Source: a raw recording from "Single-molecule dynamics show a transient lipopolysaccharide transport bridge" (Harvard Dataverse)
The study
The authors label one subunit of the machine (LptA, B, C, D or E) at a time and film single molecules in bacteria, inferred to be live Escherichia coli. Recordings are made either fast, for tracking, or slower, for spot lifetimes, in untreated cells and under several perturbations with controls.

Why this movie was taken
It is one of several lifetime recordings of LptB in untreated cells, collected to measure how long spots last. Grey is fluorescently labelled LptB, the cytoplasmic ATPase of the inner-membrane complex (tag and dye unknown). TIRF lights only the cell side next to the coverslip; cell outlines are not shown. There is no stimulus. 150 frames, 0.50 s apart, cover 0 to 74.8 s, the start of a 200 s recording. The view is a spot-rich 30.7 µm crop of an 82 µm field, 0.080 µm per pixel after 2x enlargement, smoothed, with a static background subtracted and fixed contrast; the brightest objects saturate. Bleaching and drift are uncorrected. Spots may also vanish by bleaching, blinking or leaving the lit zone; some may be dye stuck to the glass.

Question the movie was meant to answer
How long do individual LptB spots remain visible, and do they stay in place or move?

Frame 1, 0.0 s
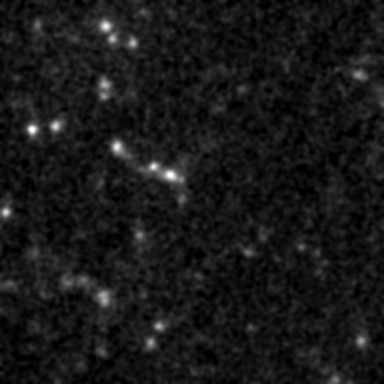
LptB powers the export of lipopolysaccharide (LPS), and in this first frame some labelled copies are localized enough to form compact spots. From other work, two LptB subunits sit on the cytoplasmic face of the inner membrane beneath LptF and LptG. Their ATP binding and hydrolysis drive LPS out of that membrane and, through LptC, onto a bridge of LptA that spans the periplasm to LptD and LptE in the outer membrane. Repeated cycles push LPS along the bridge to the cell surface, where it helps keep out many antibiotics.

A complex joined to both membranes should move little, whereas an unbridged inner-membrane complex should diffuse more freely. Spot persistence and movement therefore probe how stable the bridge is, although bleaching can end a spot early.

The cells are untreated, so this is the baseline state. About twenty spots stand out, some paired roughly 2 µm apart and several strung along a line of about 6 µm, probably within one long cell or cells lying end to end. Fainter haze between the strung spots may come from mobile or out-of-focus LptB. Brightness varies, so some spots may hold several labels. One frame cannot show whether any spot is bridged, mobile or merely dye on the glass.

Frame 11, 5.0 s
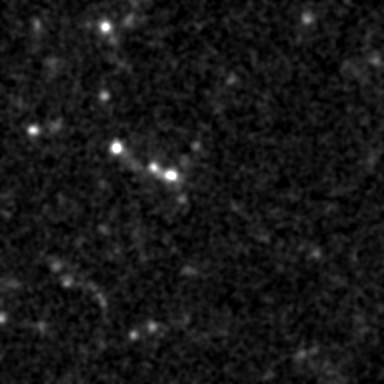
LptB is showing two behaviours: some copies are held in place, while others move or last only briefly. The brightest spots in the string, the upper bright spot and one of the left-hand pair stay within roughly 0.1 µm over 5 s. In other work, inner-membrane proteins diffuse at about 0.1 to 0.4 µm² per second (PMC4276291), enough to cover a micrometre or more in that time, while outer-membrane proteins hardly move at all (PMC11912417). These copies are therefore probably anchored, as a complex bridged to the outer membrane would be. Dye on the glass would look equally still.

Elsewhere, one of two stacked spots disappears between 4.5 and 5.0 s while its neighbour stays. Local bleaching or departure of LptB explains that better than a focus change, but the two cannot be told apart. The lower pair is rearranged, with spots now up to about 1.5 µm from their earlier places, and the curved lower-left group flickers and smears along its length. Both fit mobile LptB, although replacement by other molecules is possible.

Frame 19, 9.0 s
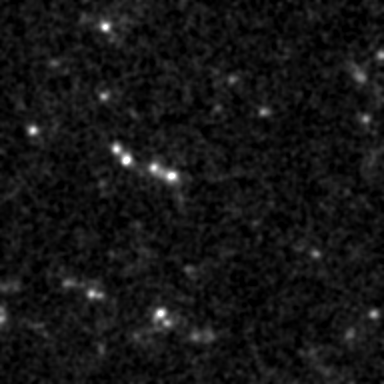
LptB still divides into a held population and a restless one. The three original bright spots in the string, the upper bright spot, the spot below it and the left-hand one all keep their places, so these copies have now outlasted 9 s without wandering, as expected if anchored or stuck to glass.

Within the string, LptB briefly forms an extra spot between the close pair at 8.5 s. At 9.0 s that spot is gone, and a bright one stands about 1.2 µm from the string's upper end. A weaker spot had already appeared there at 7.5 to 8.5 s, and one molecule crossing nearly 3 µm in 0.5 s would be fast for an inner-membrane protein, so different copies are likelier.

The lower-left LptB rearranges within a few micrometres, as if confined to one cell. Its right-hand spot largely holds from 5.5 to 7.5 s, then signal concentrates about 0.8 µm away, suggesting a short pause then movement, or exchange. The lower group rearranges even faster, with a compact spot appearing within 0.5 s, perhaps mobile LptB slowing or entering the lit zone.

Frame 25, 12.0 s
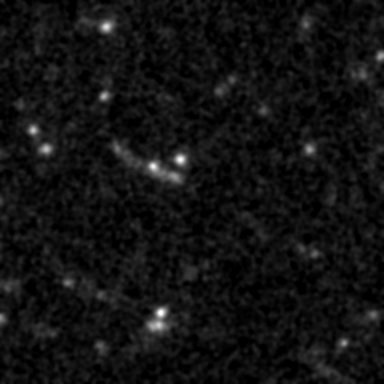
LptB is now leaving some long-held sites while others stay occupied. In the string, three copies weaken in the same half second, between 9.5 and 10.0 s. The end spot nearest the bare side, fixed since the start, drops sharply to haze; the bright spot that arrived at 9.0 s shifts about 0.3 µm and is gone, consistent with a brief stop; and the upper-end spot dims, brightens at 11.0 s, then fades to haze, which suggests blinking or exchange rather than one steadily shining label. The losses are local, since the middle spot of the same cell and spots elsewhere keep shining, so bleaching or release of LptB fits better than a focus change. Three independent losses at once would be a coincidence, so something shared within that cell is possible.

The middle spot stays put, and a faint curved band now links the sites, probably mobile LptB spread along one cell.

New LptB spots also appear. One emerges at 10.5 s about 1.4 µm from the faded end and holds through 12.0 s, probably newly captured or unblinked copies. Others appear from 11.5 s beside the left-hand spot and at centre-right.

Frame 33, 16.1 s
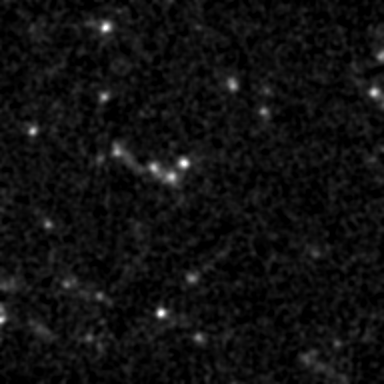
LptB held at some sites keeps its place while copies about 1 µm away move or vanish. In the lower pair, the upper spot stays put, but its companion alternately smears and sharpens, fades by 14.6 s and is gone by 15.6 s. This fits a mobile copy leaving or bleaching beside an anchored one, or beside dye on the glass. The upper spot, the one below it, the left-hand spot and the string's middle spot have now held for 16 s.

The string's end site, which faded at 10.0 s, has a compact spot again by 15.6 s. Permanent bleaching of a lone label is therefore not a sufficient explanation; blinking or newly arrived LptB could relight it. The copy that appeared nearby at 10.5 s persists but shifts about 0.3 µm, so it is probably less tightly held.

Other stays are short: one spot beside the upper one lasts about 1.5 to 2.5 s. Below the lower pair, a spot pauses from 14.1 to 15.6 s, then signal lies about 0.7 µm away, suggesting release into diffusion or exchange.

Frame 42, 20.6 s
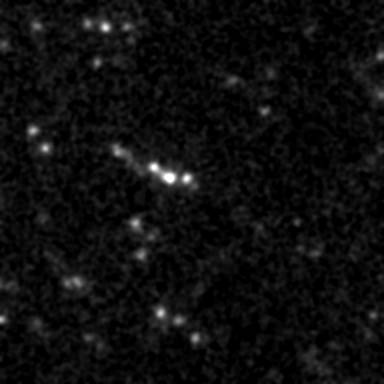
LptB keeps gaining and losing copies, and two long stays now end. The spot below the upper bright one, held since the start, lasts to 19.1 s and is gone by 19.6 s; another then stands about 2.8 µm away by 20.1 s. Bleaching or release, plus a different copy lighting up, explains this better than one molecule travelling so far. In the string, the copy present since 10.5 s persists at 20.1 s; by 20.6 s its site is empty and a spot lies 1.2 µm away, which could be release and rapid diffusion, or exchange.

At the string's relit end, signal shifts about 0.3 µm inward at 16.6 s, brightens from 17.1 s and looks elongated from 18.1 s. More than one label has probably gathered there, so this is not simply the first copy shining again. The upper, left-hand and string-middle spots still hold, as does the lower pair's persistent member, while short-lived neighbours come and go around it.

By 19.1 s, LptB also appears beside the left-hand spot and in a formerly dim area below the string; both spots persist through 20.6 s, perhaps newly captured copies.

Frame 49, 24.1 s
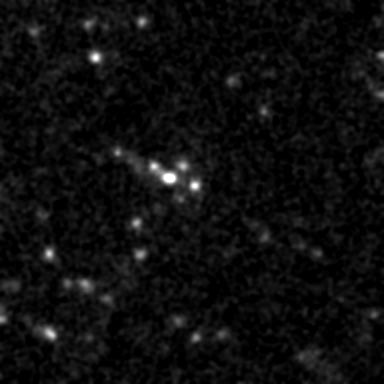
Two of the longest LptB stays end in this interval, by departure or bleaching. The upper spot, held since the start, lasts to 22.6 s and is gone by 23.1 s. Both left-hand spots also go, one by 21.6 s and the other between 22.1 and 23.1 s. The string's brightest spot and two spots below it hold still throughout, so a general focus change is unlikely. Stays already under way at 0 s are longer than the 22 s recorded.

A new stay begins at lower left: LptB appears faintly at 21.1 s, sharpens by 21.6 s and keeps its place through 24.1 s, as expected of a copy newly anchored, though unblinking fits too. Beside the string's brightest spot, LptB slides about 1 µm in small steps between 22.6 and 24.1 s, ending within about 0.25 µm of where a copy sat until 20.1 s. That looks like one mobile copy drifting back toward a former site. Right beside it another copy becomes bright at 22.1 s and stays, suggesting loosely and firmly held LptB side by side.

In the lower group, the spot held since 9.0 s vanishes within 0.5 s while another holds. LptB at lower left smears and re-forms, still probably mobile.

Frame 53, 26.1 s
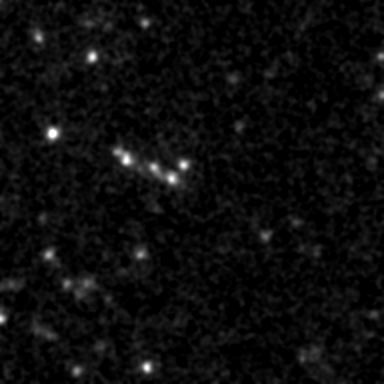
LptB keeps exchanging at nearby sites, with several stays ending as new ones begin. Below the string, the upper of two held copies vanishes between 24.1 and 24.6 s while its partner 2.6 µm away stays, so the loss is local. Within the string, the brightest site shrinks from a broad, saturated spot to a compact one by 25.1 s without going dark. Probably one of several labels there bleached or left, supporting the earlier idea that LptB had gathered. The copy that remains lies about 0.25 µm from the spot that shone at this end until 9.5 s, so it is probably a different complex.

The bright copy at the end beyond it disappears by 25.1 s as a neighbour 1.8 µm away brightens. Weaker signal already stood at that neighbour's place at 24.1 s, so a coincidence of loss and brightening is likelier than one fast jump.

LptB also lights up left of the string at 25.6 s, already bright, and near the bottom from 25.1 s. At 26.1 s a copy sharpens about 1 µm from the string's upper end, out of faint haze, perhaps mobile LptB slowing. The lower-left copy that sharpened at 21.6 s still holds.

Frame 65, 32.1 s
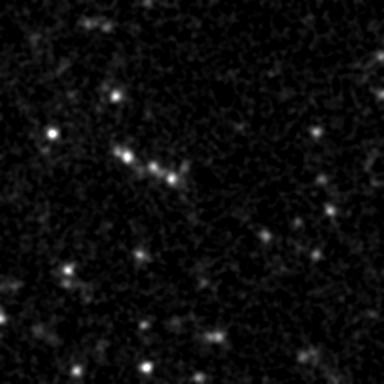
LptB is again concentrated in the same small region of the string after a dim gap. The copy about 1 µm from the string's upper end is gone by 27.6 s, leaving spread-out signal. A weaker compact spot stands at nearly the same place from 29.6 s, and at 32.1 s it is bright again, within about 0.25 µm of the old position. That could be a fluctuating label or a second copy caught nearby; it could also be mobile LptB pausing, so repeated capture is not proven. Meanwhile the string's middle and end sites hold throughout, while their close neighbour lasts to 31.6 s and is nearly gone at 32.1 s.

In the lower-left group, formerly smeared LptB resolves into separate spots by 27.1 s. The upper one stays put through 32.1 s, and the lower one until about 31.1 s, so LptB here is not purely mobile.

New stays begin elsewhere at 28.1 s: one near the bottom, joined by a second close copy at 32.1 s, and one at right. The bright copy left of the string has now held since 25.6 s, as expected if anchored or stuck to glass.

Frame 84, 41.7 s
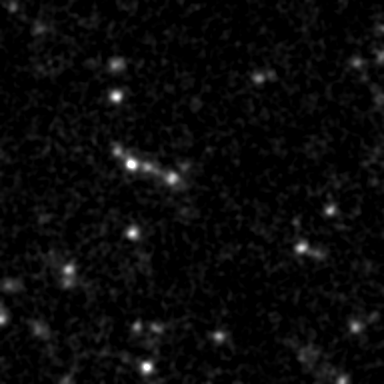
LptB loses its longest-held place in the string, while another copy shows that a vanished spot is not proof of release. The string's middle spot, fixed since 0 s, holds to 34.6 s; at 35.1 s a brighter spot flashes about 0.4 µm away, and from 37.6 s a dimmer one sits about 0.5 µm from the old site on its other side. A different copy probably took over after the first bleached or left.

The copy above the string's upper end is bright at 33.6 s, dark from 35.1 s and back by 37.1 s within about 0.05 µm of its old position. Blinking of one held label explains that best, although dye on the glass could do the same, and a fixed site catching a second copy is possible. The end site's neighbour also fades and returns in place, dim at 36.1 and 37.6 s, before weakening after 40.7 s.

The bright copy left of the string, present since 25.6 s, is gone by 33.6 s. The string's end site holds throughout, about 17 s since a single compact copy was left there. The bright LptB near the string's upper end is gone by 33.1 s; the one appearing at 41.2 s shifts about 0.2 µm by 41.7 s and lies about 0.7 µm away, so the same capture site is unlikely.

At lower right, LptB begins a stay by 37.1 s, and below the string a bright copy lights up by 40.7 s; both hold to 41.7 s.

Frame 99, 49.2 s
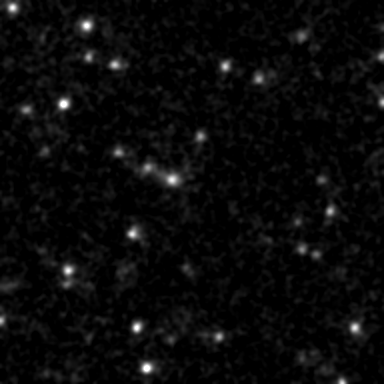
LptB keeps lighting the same sites after dim gaps, so visible time probably underestimates how long some copies stay put. Left of the string, a copy is bright at 46.7 s, faint at 48.2 s and bright again at 49.2 s within about 0.1 µm, most simply one held label flickering. Inside the string, the bright LptB of 41.7 s is gone at 43.2 s, and signal peaks about 0.2 µm away at 46.7 s before fading by 49.2 s. Here blinking and a mobile copy pausing on the way through remain equally plausible.

The string's end, middle and upper-end sites hold throughout, bringing the end site's present copy to about 24 s. Repeated arrivals could lengthen that apparent stay.

The copy above the string disappears by 43.7 s just as LptB about 2.6 µm beyond brightens sharply. Weaker signal already stood there, so a different copy is likelier than a jump. A new stay near the top lasts from 46.2 s, and the lower-right copy now exceeds 12 s. The bright copy below the string keeps its place throughout.

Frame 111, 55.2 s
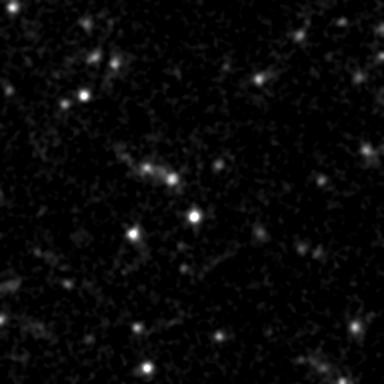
LptB shows a fresh, firm-looking stay while diffuse LptB still seems to share the string's cell. A bright copy lights up by 50.2 s about 3.5 µm beyond the string's end and keeps its place through 55.2 s, as expected of an anchored complex, though unblinking fits too. Inside the string, a second spot stands 0.8 µm from the middle site at 51.2 s and is gone by 52.2 s, probably mobile LptB pausing beside held copies. The upper-end site fades to haze by 52.2 s, while the middle and end sites persist, bringing the end site's present copy to about 30 s.

At left, LptB drops abruptly between 50.2 and 51.2 s but stays faintly lit in place, which suggests that one of several labels bleached or left. In the lower-left pair, the upper copy, in place since 27.1 s, vanishes by 53.2 s while its partner 1.1 µm away remains, so the loss is local. The lower-right copy now exceeds 18 s.

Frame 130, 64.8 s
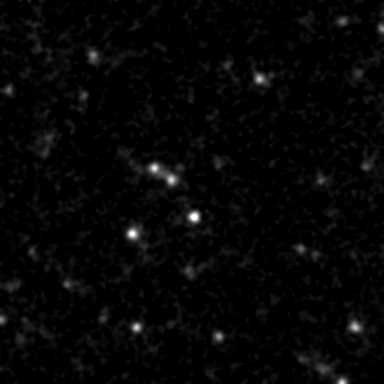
LptB now separates more clearly within the string's cell. At the end site it stays fixed, about 40 s since its present copy was left alone there, while LptB at the middle site moves off. The middle spot holds to 57.7 s; then signal slides about 1.2 µm toward the end site by 59.2 s and is only haze at 59.7 s, a pace expected of a protein diffusing in the inner membrane, although two copies could contribute. A spot sharpens about 0.4 µm from the old middle site at 61.7 s, turns to haze at 63.3 s and re-forms at 64.8 s, about 0.6 µm from its 55.2 s position. That fits mobile LptB pausing, or successive copies, so the middle region's long occupancy should not be read as one anchored complex.

Another copy stops about 2 µm beyond the end from 56.2 to 60.7 s and is gone by 61.7 s, a short stay ended by release or bleaching.

At left, the copy lit at 55.2 s drops abruptly by 57.7 s yet stays faintly lit in place, probably losing one of several labels. Near the bottom, a bright copy in place since 25.1 s vanishes between 61.2 and 61.7 s while others hold, again a local loss after about 36 s. The lower-right copy now exceeds 27 s, and the one lit by 50.2 s exceeds 14 s.

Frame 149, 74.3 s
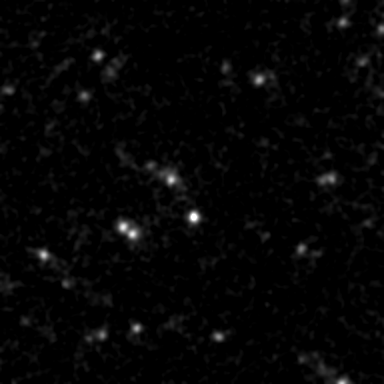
LptB held at fixed sites now gains close neighbours, while another long stay ends. Below the string, the bright copy held since 40.7 s dims by 71.3 s, then a second spot appears about 0.9 µm from it by 72.8 s and is equally bright at 74.3 s. The first keeps its place, so a newly caught or unblinked copy is likelier than one molecule moving. Another copy lights up at far left by 72.8 s and stays.

The lower-right LptB, in place since 37.1 s, drops to a faint trace after 67.8 s, an apparent stay of about 31 s; others keep shining, so it bleached or left.

In the string, the middle signal fades at 67.8 s, re-forms about 1 µm away at 69.3 s, shifts back, then dims, supporting mobile or successive copies. A neighbour 0.8 µm from the end site lasts only from 71.3 to 72.8 s. The end site's present copy reaches about 49 s, and the one lit by 50.2 s exceeds 24 s: both fit anchoring, though dye on the glass remains possible.

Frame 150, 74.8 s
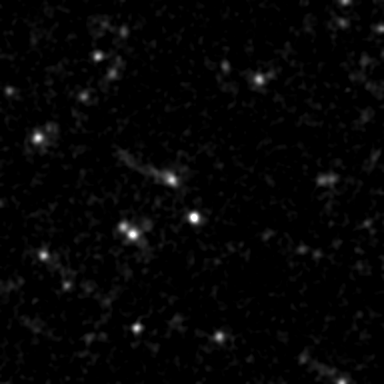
LptB ends the movie still divided between held copies and copies that come and go within half a second. A bright spot lights up at left where almost nothing showed at 74.3 s, and its nearest bright neighbours stay put. This was probably a copy slowing, unblinking or entering the lit zone, but one frame cannot show that it is anchored. Near the bottom, a spot fades almost to haze while another 2.8 µm away holds, again a local loss.

In the string's cell, the small spot 2 µm from the end site dissolves into a faint, continuous band, as expected if mobile LptB smears along the cell. The end site's present copy has held for about 50 s, and the copy beyond it, lit by 50.2 s, is unmoved.

Below the string, one of the paired spots dims as the other brightens, both in place. Exchange between them is not shown, since independent flicker would look the same.

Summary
LptB is the ATPase that powers LPS extraction from the inner membrane. Known work places it beneath LptF and LptG, feeding the LptC–LptA–LptD bridge to the outer membrane, whose proteins hardly diffuse (PMC11912417). In these untreated cells, labelled LptB stayed divided between held and restless copies throughout. Several spots present at 0 s kept their places until 19–23 s, and the string's middle one until 34.6 s, then vanished while neighbours kept shining. Other spots lasted from half a second to a few seconds, and haze smeared along apparent cell bodies. At the string's end, LptB was bright from 0 s, fell to haze at 10.0 s and was lit again by 15.6 s; several copies then seemed to overlap until one was left at 25.1 s, which held to 74.8 s, about 50 s. Other long stays lasted about 36 s near the bottom (25.1–61.2 s), 34 s below the string (40.7 s to the end) and 31 s at lower right (37.1–67.8 s). Held copies are probably bridged complexes and restless ones unbridged, but no marker shows this directly, and glass-bound dye can also look fixed.

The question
Partly answered. Visible LptB spots last from about 0.5 s to at least 50 s, and many of the brightest stay within roughly 0.1 µm for seconds to tens of seconds. The end site's spot at 26.1, 55.2 and 74.8 s and the two bright ones below it at 55.2 and 74.8 s show this best. Others shift, smear or are replaced within 0.5–2 s; for example, the string's middle signal slid about 1.2 µm between 57.7 and 59.2 s. A second untreated LptB recording shows the same mix of brief and tens-of-seconds spots. True residence times remain unclear. Bleaching and blinking shorten stays, repeated arrivals lengthen them, stays under way at 0 s or 74.8 s are cut off, and 0.5 s sampling links fast-moving copies poorly.

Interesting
First, LptB relights the same places, with differing precision. A copy above the string went dark at 35.1 s and returned by 37.1 s within 0.05 µm, most simply a blinking held label. The lasting spot at the string's end sits about 0.25 µm from the one lost at 10.0 s, so a different complex is likelier there, perhaps in a region rich in outer-membrane partners; LptD is known to cluster (PMC11912417). I am confident of the recurrence, less of its cause. Imaging LptB and LptD in two colours, with fixed-cell and unlabelled controls, would help.

Second, some spots drop abruptly but stay lit in place (two separate left-hand sites, at 50.2–51.2 s and by 57.7 s). The two LptB subunits of one complex could bleach in turn, or several complexes could cluster. Confidence is moderate; bleaching-step counts against a one-label standard would test it.

Third, held and mobile LptB seem to share one cell, as a faint band beside the fixed end site at 74.8 s. Bridged and unbridged pools may coexist or exchange. Confidence is low to moderate without cell outlines; fast tracking with outlines and LptA depletion would test it.

